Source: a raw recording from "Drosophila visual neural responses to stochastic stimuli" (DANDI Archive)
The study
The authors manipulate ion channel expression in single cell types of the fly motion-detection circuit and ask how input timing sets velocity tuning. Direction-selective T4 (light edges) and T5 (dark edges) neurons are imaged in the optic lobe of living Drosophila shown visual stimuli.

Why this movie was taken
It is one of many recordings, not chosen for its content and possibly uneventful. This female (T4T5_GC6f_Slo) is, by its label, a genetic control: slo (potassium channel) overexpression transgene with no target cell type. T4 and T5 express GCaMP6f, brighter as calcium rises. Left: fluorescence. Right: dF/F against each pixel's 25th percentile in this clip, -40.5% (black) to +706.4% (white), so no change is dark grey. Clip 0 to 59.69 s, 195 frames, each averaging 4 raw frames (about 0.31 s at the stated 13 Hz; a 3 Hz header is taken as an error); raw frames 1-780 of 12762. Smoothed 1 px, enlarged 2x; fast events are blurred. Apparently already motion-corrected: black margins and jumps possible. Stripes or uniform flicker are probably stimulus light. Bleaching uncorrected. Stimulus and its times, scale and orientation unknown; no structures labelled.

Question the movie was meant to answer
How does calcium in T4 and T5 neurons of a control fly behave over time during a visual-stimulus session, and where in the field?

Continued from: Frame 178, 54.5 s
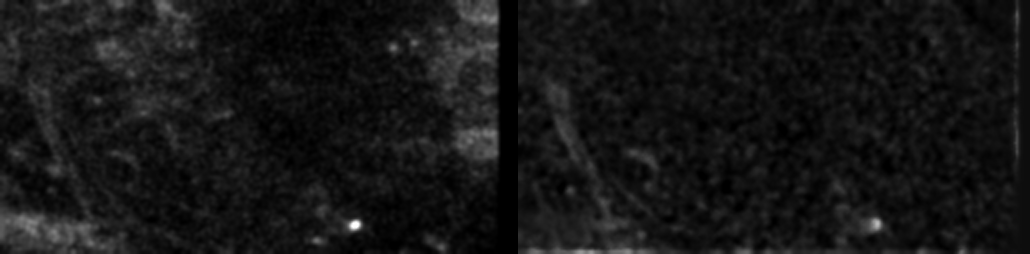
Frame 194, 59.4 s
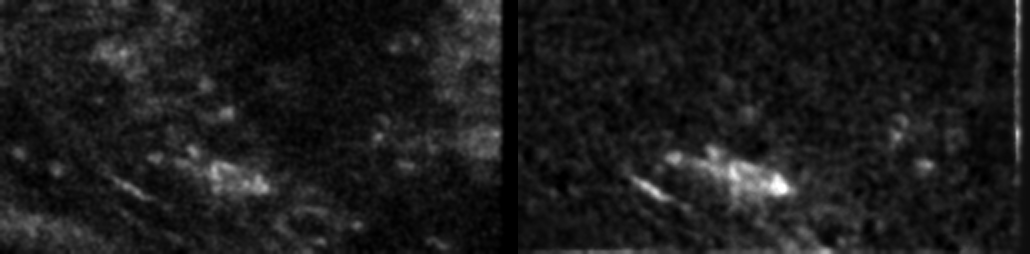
T4 and T5 activity passes from the fibre bundle through a weak, longer-lasting event to another strong bout as the clip nears its end. The bundle stays raised until 56.9 s, but its bright strand changes: a thin fibre running to the lower border stands out at 56.0 s, so its axons are probably active at different times. The tissue shifts slightly sideways then, by much less than the spacing of the strands. The bright spot peaks at 55.1 s and has lost most of its signal by 56.0 s. Stray light climbs again from about 55.5 s.

The elongated neurite and round spot that fired at 33.8 s are then moderately active, most clearly at 57.8–58.5 s, as they were near 9 and 32.5 s early in the other two rises in light. At 59.1 s a line near the small spots rises, and by 59.4 s a beaded arbor beside it reaches the top of the dF/F scale, with a short process beside it. This closely repeats the pattern at 11.1–11.4 s, 48 s earlier. So exact a repeat points to a recurring stimulus rather than spontaneous activity. Weaker spots appear toward the edge neuropil.

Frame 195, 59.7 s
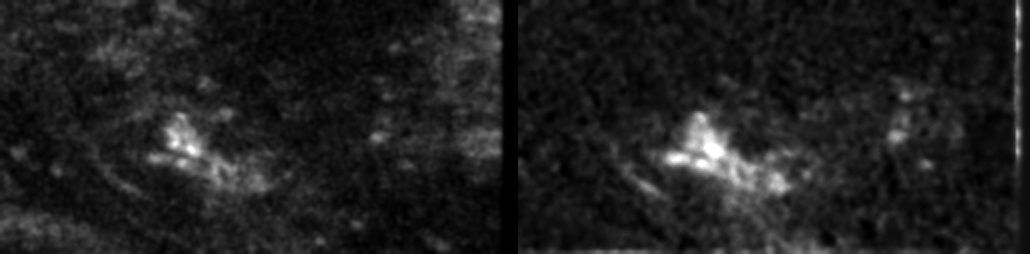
T4 and T5 calcium is shifting along the arbor as the clip ends, from the end nearest the edge neuropil to the opposite end. Within 0.3 s the tip that was brightest falls to a moderate level, while branches at the other end, at or only modestly above baseline before, expand into a knobbed cluster at the top of the dF/F scale. The middle stays partly raised, so the two ends probably belong to neighbouring neurites with staggered inputs. The short process beside them dims, as it did at 11.7 s.

The active pattern is nearly the one seen at 11.7 s, reached through the same steps from the same starting sites, and again while stray light rises. A repeated bright edge moving the same way is therefore the likely cause. Toward the edge neuropil, one weak spot fades as others slightly beyond it stay active or rise, in broadly the same direction. The 33.2–34.5 s and 45.2–46.8 s sweeps ran roughly the opposite way, presumably for the opposite motion direction.

Nearby resting spots hold position, but softer edge bands leave slight depth movement possible.

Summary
T4 and T5 neurons compare differently timed inputs from neighbouring points in visual space. From other work, preferred-direction motion depolarises them, calcium enters, and their axons carry the signal to lobula plate layers. In this control fly, GCaMP6f shows neurites mostly at rest, broken by brief calcium sweeps across neighbouring neurites. The first (11.1–12.6 s, after weaker activity from 8 s) ended in a compact arbor with an active fibre bundle. A second (23.1–24.6 s) ran the same way. The third (33.2–34.5 s) and fourth (45.2–46.8 s, after about 9 s of quiet) ran the opposite way. The last (59.1–59.7 s) repeated the first sites in the same order 48 s later. Stray light in the tissue rose or fell around each sweep, with similar timing in other flies of the set, so moving bright and dark edges are the likely drive. Weaker activity at 16–20 s, 27.4 s and 52.6–55 s came with nearly steady light and is less easily explained.

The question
Largely answered. Calcium in this control fly rises in discrete local bouts, often within 0.3–0.6 s, and most sites then lose about half their signal every 0.3 s. Active sites pass between neighbours, crossing the neuropil opposite the edge neuropil in about 1.5–2 s. The strongest are there and deeper toward mid-field; weaker ones lie nearer the edge neuropil, which stays bright with little dF/F. During steady light at 36–45 s the population is silent. The movie cannot show visual tuning, separate T4 from T5 or assign layers, because the stimulus is inferred only from stray light and scale and orientation are unknown. One control clip cannot show an effect of Slo. Slight depth movement also limits fine outlines.

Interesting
1. Sweeps came in an ordered set: one direction as light rose and then fell, the opposite direction for the next rise and fall, then the first again. This could be bright and dark edges in opposite directions, read by different T4 and T5 subtypes. Confidence is high for the order, moderate for the cause. Test: align to stimulus times, and image one subtype with a split-GAL4 line.

2. One elongated cluster and round spot fired strongly at 12.0 and 33.8 s, in opposite sweeps under rising light, but barely in the two sweeps under falling light. They may be light-edge (T4) neurites, perhaps overlapping cells with opposite preferences. Confidence is moderate for the pattern, low for the identity. Test: sparse labelling with edges of both polarities in both directions.

3. The edge neuropil was bright but had little dF/F. It may hold dense GCaMP6f or high resting calcium that hides small rises, or cells whose receptive fields were not stimulated. Confidence is moderate that the response was weak here, low on the cause. Test: co-express a calcium-insensitive red marker and map receptive fields across the whole visual field.

